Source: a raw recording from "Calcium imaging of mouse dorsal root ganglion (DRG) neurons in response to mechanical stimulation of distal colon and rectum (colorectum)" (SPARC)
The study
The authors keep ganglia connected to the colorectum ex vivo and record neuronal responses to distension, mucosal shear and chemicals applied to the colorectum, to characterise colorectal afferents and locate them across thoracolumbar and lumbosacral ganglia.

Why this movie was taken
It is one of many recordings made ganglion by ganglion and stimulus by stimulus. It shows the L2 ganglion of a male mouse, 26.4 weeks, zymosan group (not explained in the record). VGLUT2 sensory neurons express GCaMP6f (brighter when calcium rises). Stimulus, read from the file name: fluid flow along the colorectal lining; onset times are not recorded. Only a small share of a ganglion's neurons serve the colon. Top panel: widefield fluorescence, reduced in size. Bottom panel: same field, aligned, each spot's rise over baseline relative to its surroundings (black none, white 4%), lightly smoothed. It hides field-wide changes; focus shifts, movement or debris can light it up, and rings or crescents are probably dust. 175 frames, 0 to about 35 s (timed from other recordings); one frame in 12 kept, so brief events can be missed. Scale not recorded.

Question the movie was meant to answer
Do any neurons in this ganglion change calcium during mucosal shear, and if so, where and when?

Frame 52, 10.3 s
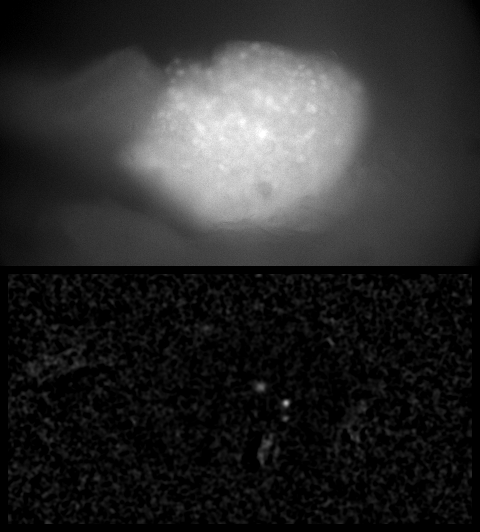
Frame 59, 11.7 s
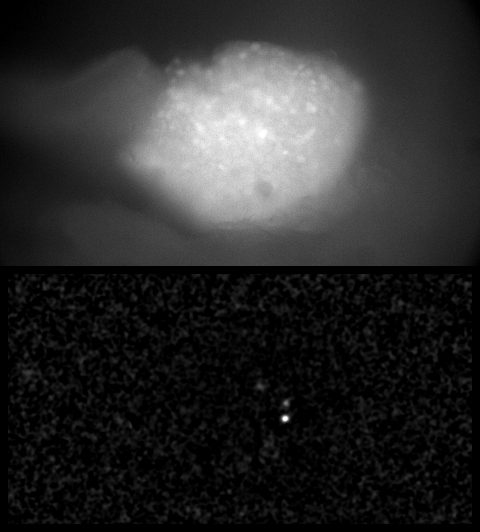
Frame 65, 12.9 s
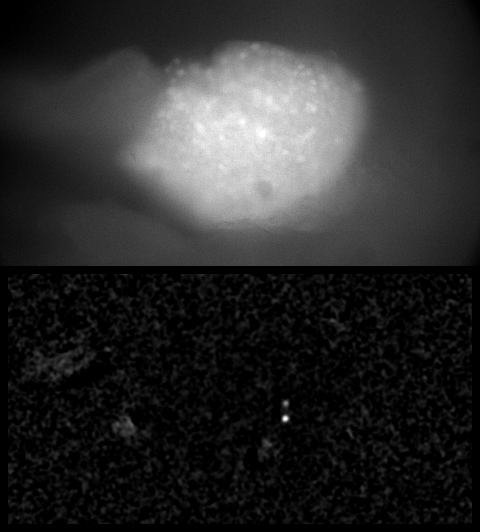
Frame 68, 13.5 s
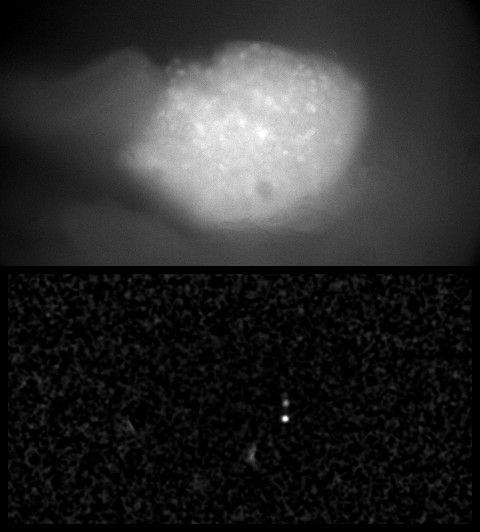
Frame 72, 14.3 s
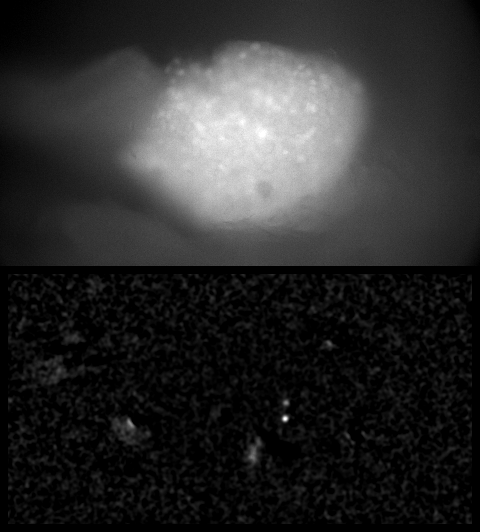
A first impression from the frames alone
One neuron reloads repeatedly on a declining envelope. Seen: peaks near 11.5, 13.3, 16.7, 19.5, 21.5 and 24.3 s, spaced 1.6-3.7 s and generally falling after the first two. The soma stays in place through opposite tissue positions. No other cell shows this pattern. Known: calcium rises need renewed entry or release. Inference: it could be intrinsic bursting, rhythmic gut contraction felt by the ending, or pulsing flow with adaptation. My summary reports similar waves here during distension, which makes an intrinsic or contraction-driven rhythm worth testing.

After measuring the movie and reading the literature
Gut-sensing neuron re-brightens during colon flow
One sensory neuron in a mouse L2 ganglion brightened about 10 s into a colon-flow recording, then dimmed over some 15 s with repeated real re-brightenings; what paces them, and whether they are truly rhythmic, could not be tested here.

What could not be tested comes first: without valve times, gut pressure or the full-rate trace, neither the trigger nor the pacing of this signal can be established.

A sensory neuron in the L2 ganglion lights up about 10 s into a colon-flow recording and fades over some 15 s. The first reader saw it brighten again on the way down, and that is correct. In the raw fluorescence the cell is flat for 10 s, climbs to 8.6% at 11.5 s, and peaks again near 13.3, 16.7, 19.5, 21.5 and 24.3 s. The ripple is more than twice what frame noise would give; 0 of 2000 noise simulations reached it. It survives different apertures and unregistered frames, with a fixed spot and flat surround. Keeping one frame in 12 hardly changes simulated ripple size. The reader's refuting case is rejected.

The cell very probably serves the colon. The same spot brightens by about 10% during distension, though without this train, and is silent in both Lyr2 recordings. Its rise begins in the frame where the tissue starts to move. I infer that flow began then.

The pattern is uncommon but not unique: 2 of 28 active traces in six movies have at least seven fairly evenly spaced peaks, this cell and one in L6, both during flow.

The meaning stays open. GCaMP6f takes about 1.3 s to clear one spike, so uneven firing gives ripples. Fully random spikes fit the ripple size only if each adds about 0.5-1%, and then six peaks are uncommon (3-36% of runs). At the source's 3.5% per spike, random firing makes ripples larger than seen in every run. Moderately regular firing fits better. Against all of these, power near 2.7 s is somewhat concentrated (p 0.03-0.15, chosen after seeing the data). That leaves a rhythm possible, not shown. Vertical tissue motion follows calcium by about 0.8 s with a nominal p of 0.016 that fails correction; sideways jitter and dust flips are unrelated.

The source paper already says that flow evokes spikes usually below 2 Hz, resolvable one at a time, and names a class responding to both stimuli. I could not see its figures. What is left as new is one cell's timing. Best reading: a colorectal afferent with declining, uneven firing (about 60%, inference). The 60-frames-per-second trace with colon pressure and valve times would decide it.

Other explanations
1. Gut contractions or slow waves modulating the ending. For: intervals near 2-3 s; power concentration higher than firing models (p 0.03-0.15); vertical tissue motion correlates (r 0.52, nominal p 0.016) with calcium leading by about 0.8 s. Against: fails correction; no shared ripple in the neighbouring active cell; no gut record. About 18%.

2. Intrinsic bursting. For: one L6 cell of 28 traces has a similar train. Against: this cell is silent before 10 s and shows no train when driven by distension. About 10%.

3. Pulsing flow. For: sideways jitter grows during the response. Against: the source used hydrostatic columns with valves; jitter is unrelated to the ripple (r 0.10). The 0.76 s jitter period may itself be aliased. About 8%.

4. Smooth decay modulated by focus, motion, dust, noise, projection or excerpting. Against: noise test, fixed centroid, unregistered data, flat surround; keeping one frame in 12 left simulated ripple size almost unchanged (for example 0.60 against 0.58). About 4%.

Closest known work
Nearest, PMC7991386 (opened): same preparation, indicator and shear; repeated low-rate transients under shear; cells responding to both stimuli. Left as new: only the peak times, decline and semi-regular 2-3 s spacing of this one L2 cell, not found in the passages read.

PMC6513768 (opened): the same group's lumbosacral predecessor. Figure 3C caption and text give a typical response to luminal shear flow; transients summate above 0.5 Hz. Differs: L5-S1; intervals not analysed in the passages read.

PMC3791392 (opened): stretch-evoked calcium transients in mouse colon afferent endings with muscle paralysed by nifedipine, so contraction is not needed for firing. Differs: endings, stretch.

PMC11017743 (opened, targeted passages): spontaneous DRG transients in an inflammatory pain model. Differs: L4, in vivo.

PMC7806270 (abstract only): colonic pacemaker cells at about 15 cycles/min (4 s); a lead for the contraction rival, slower than the 2.6 s mean here.

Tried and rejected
The first extraction used a wrong panel offset (270 instead of 266) and fell 4 px beside the cell; its weak trace and 'ordinary' noise rank are discarded. A first registration call failed on a library argument. Maximum prominence against a noise null was uninformative. The idea that Lyr1 and Lyr2 shear are simultaneous focal planes was not borne out: their motion traces differ. Excess-fluctuation scores in a check mix slow envelopes and dust with ripples, so they were not used for uniqueness; a check was. My first statement that random spikes simply reproduce the train was too strong: it hid the mismatch at the published spike size. A check tests aliasing for random and near-regular firing, not for a perfectly clocked train near the 5 Hz sampling rate. A check leaves out dust and nerve-edge sites and cells below about 2.5%; some sites recur across movies, so 28 is traces, not cells.

